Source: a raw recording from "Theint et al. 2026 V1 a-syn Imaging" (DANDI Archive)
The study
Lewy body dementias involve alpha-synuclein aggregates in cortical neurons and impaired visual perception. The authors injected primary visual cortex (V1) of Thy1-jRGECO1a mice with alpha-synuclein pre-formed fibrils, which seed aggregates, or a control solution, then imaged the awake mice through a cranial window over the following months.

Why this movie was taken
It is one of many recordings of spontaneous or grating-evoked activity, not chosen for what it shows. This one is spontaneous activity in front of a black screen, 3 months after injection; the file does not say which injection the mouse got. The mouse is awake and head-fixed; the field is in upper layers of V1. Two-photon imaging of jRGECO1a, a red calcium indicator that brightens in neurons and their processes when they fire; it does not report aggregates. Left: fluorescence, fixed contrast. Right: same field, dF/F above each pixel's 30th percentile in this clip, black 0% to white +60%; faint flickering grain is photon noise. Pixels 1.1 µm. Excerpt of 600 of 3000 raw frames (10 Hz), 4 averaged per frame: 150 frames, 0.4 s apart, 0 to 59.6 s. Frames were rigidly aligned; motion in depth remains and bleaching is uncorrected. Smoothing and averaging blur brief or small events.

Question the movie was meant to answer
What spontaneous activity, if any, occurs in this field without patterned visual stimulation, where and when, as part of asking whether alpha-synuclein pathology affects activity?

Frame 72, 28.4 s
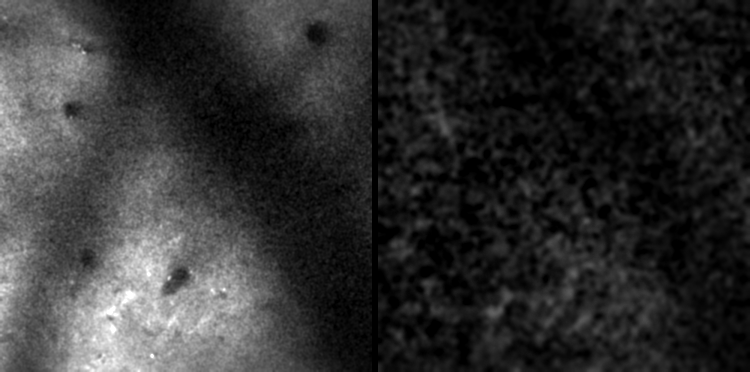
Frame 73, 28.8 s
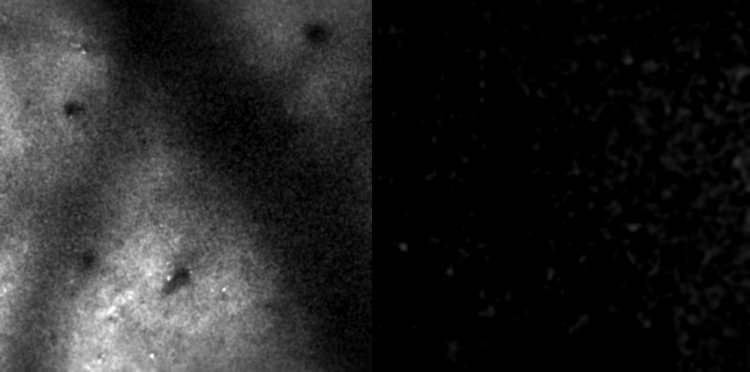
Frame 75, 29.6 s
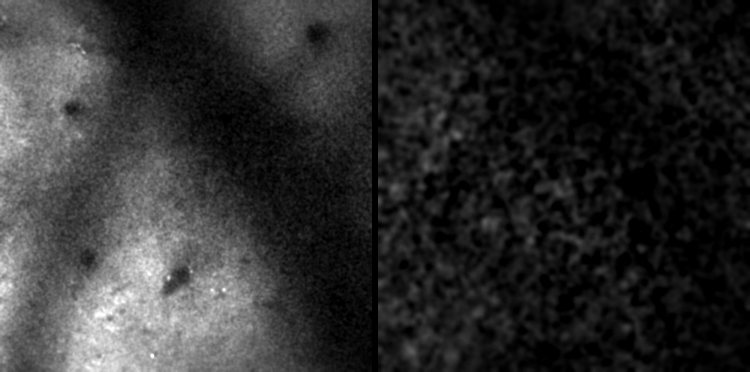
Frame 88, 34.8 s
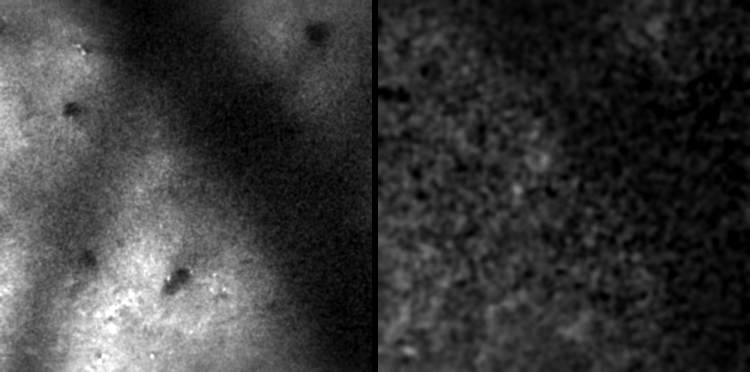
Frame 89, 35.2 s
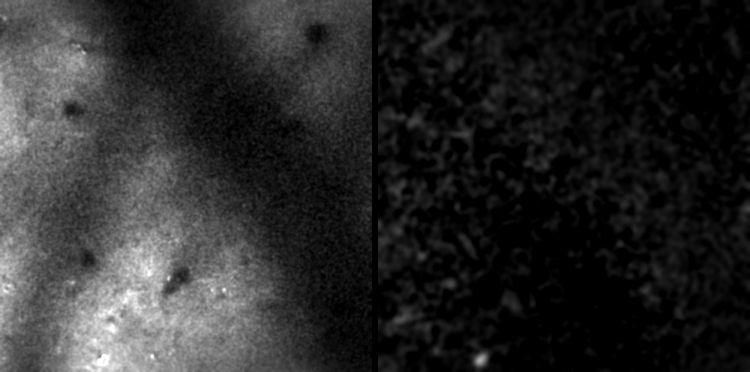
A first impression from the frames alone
One structure fires in bouts, with its two largest events as neuropil falls or sits low. Seen: after about 22 s of near quiet, this structure peaks near 23, 27, 31 to 34, 38, 40, 42 and 50 s, then is silent. Its two events at the +60% display limit (27.2 s, 37.6 to 38.0 s) come when neuropil is near baseline or falling; smaller ones (31.2, 32.0, 42.0, 50.4 s) ride on lifts. Established: jRGECO1a in Thy1 lines halves within 0.2 s, so the 0.4 s plateau at 38 s needs continuing calcium entry. Inference: shared input may give modest responses, while the largest events may be self-generated bursts or dendritic plateau potentials. Early intervals of roughly 4 s hint at a slow pace but are too few to call rhythmic. This is the clip's best evidence of real firing.

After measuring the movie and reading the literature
One cell fires in bouts alongside its neighbourhood
A small cell-like structure in mouse visual cortex really does fire about eight times in a minute after a quiet start, but all eight firings come when the surrounding tissue is brighter than usual, so nothing here shows that its biggest bursts are self-driven.

Tests that could not be run, or went against my reading, come first. The full 10 Hz recording, a z-stack and the source preprint were not available. Onset-step and rise-before-peak tests were null or weak (p = 0.25, 0.06, 0.12), and this site does show the reader's trend: both largest peaks fall on falling neuropil (p 0.05-0.07, uncorrected), the only 1 of 15 multi-event sites in this field to do so.

What is there: a small structure in the lower-left wedge, about 12 um wide with a tapering process, fires in 8 bouts after 22 s of near quiet. In-plane motion, repeated frames and drift do not explain it. The reader's times are essentially right.

The wider claim is not. The neuropil around the cell is above its median at 8 of 8 peaks, and more than 40 px away at 7 of 8 (p = 0.007 and 0.027). Removing the signal shared with vessels and the dark band leaves 8 of 8 in both, so laser or haemodynamic dimming is not the cause. The cell's coupling to distant neuropil ranks first of 29 sites. The 38 s bout begins with a 99th-percentile lift; the 27.2 s bout with only a modest one. In five other movies, 208 of 309 sites have larger events on higher neuropil, and 36 of 309 have both largest peaks on falling neuropil: the pattern is common and not a rule.

Kinetics account for the appearance. Half-decay in Thy1-jRGECO1a is 110-180 ms. With 4-frame averaging, the 38 s bout needs about 1 s of calcium entry and 27.2 s about 0.6 s. A spike train that outlasts a brief lift peaks as neuropil falls. Spikes, plateau and synaptic drive were not told apart; that part is inference.

Averaging could move a peak by one frame and the display ceiling hides the largest values, so the -0.009 fall at 27.2 s is fragile. The excerpt is one fifth of the recording, so the quiet start may be chance (any such gap p = 0.20). Depth motion is not excluded. The injection is unknown, so pathology is untested.

Firing on top of shared neuropil is established in mouse V1, and variable population coupling too. This is one ordinary active neuron.

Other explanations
1. Self-generated bursts or dendritic plateaus for the largest events: about 7%. For: both largest peak on falling neuropil (p 0.05-0.07, uncorrected), the only 1 of 15 multi-event sites in this field to do so; entry at 38 s lasts about 1 s. Against: 8 of 8 peaks on above-median local neuropil, top coupling of 29 sites, 38 s preceded by a 99th-percentile lift, same pattern in 36 of 309 sites elsewhere. The needed test (10 Hz, 3000 frames, voltage or dendrite-soma imaging) cannot be run here.
2. Axial motion into focus: about 7%. For: vessel lumens and dark band vary 4-5%; image-match proxy correlates weakly with the site (r = 0.31) and is high at 23.2 s (0.690, near the clip maximum). Against: proxy is within 1.5 s.d. of the mean at the two largest (0.684, 0.677; mean 0.669, s.d. 0.010), one cell-shaped patch changes, other sites fire at other times, decay matches the indicator. Not excluded: no z-stack.
3. Annulus contaminated by the cell's own blurred light: may add to local coupling; far neuropil (>40 px) still agrees, more weakly.
4. alpha-synuclein hyperactivity: untestable, injection unknown and aggregates not imaged; under 5%.
5. Pacemaking: not supported (CV 0.61, 8 bouts).

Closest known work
NEAREST: PMC5519560 (opened, passages): V1 layer 2/3 neuropil is coherent over at least 200 um, taken to reflect inputs shared across cells, while single cells fire stochastically. Same: local firing over shared neuropil. Differs: OGB/GCaMP6s, visual drive. Left as new here: nothing beyond one example cell.
PMC7224697 (opened, passages): population coupling varies across 15,281 mouse visual cortex neurons, citing Okun 2015; differs in visual stimulation and no sorting by event size.
PMC6181368 (opened, passages): Thy1-jRGECO1a half-decay 110-180 ms; supports the reader's kinetics; grating responses, not spontaneous bouts.
PMC8643497 (opened, passages): raised spontaneous transient rate and amplitude in awake S1 after fibril seeding; not V1, GCaMP6s.
PMC11452489 (not opened, abstract opening): large calcium transients often reflect spike-plateau complexes in culture; relevant to rival 1, not in vivo.
PMC6974354 (not opened, abstract opening): V1 layer 5 tuft transients highly coupled to soma; relevant if this is a dendrite.

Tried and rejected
- Left panel for event size: up to 56% of mask pixels saturate. The ring in the first difference image is at least partly this; the unsaturated map shows a filled body.
- 'Every event follows a lift': not claimed; onset test null (p = 0.25), rise-before-peak p = 0.06 and 0.12.
- 'Small events on falls refute the rule' was too strong: only 2 of the 6 smaller bouts (23.2, 32.4 s) peak on falling neuropil, by -0.005 and -0.037.
- 'Clip's best evidence of real firing': 29 sites pass the same threshold; strongly active but not unique.
- A check was a failed script (syntax error), rerun as a check.
- Processing: raw data here are 600 of 3000 frames, single plane, 4 averaged. Averaging could shift an apparent peak by up to one 0.4 s frame, enough to change 'falling' to 'rising' at 27.2 s (step -0.009), and the ceiling hides which large event is bigger. The 60 s excerpt was 20% of the recording, so quiet-bout-quiet may be an excerpt effect. It could not create the cell-shaped signal.

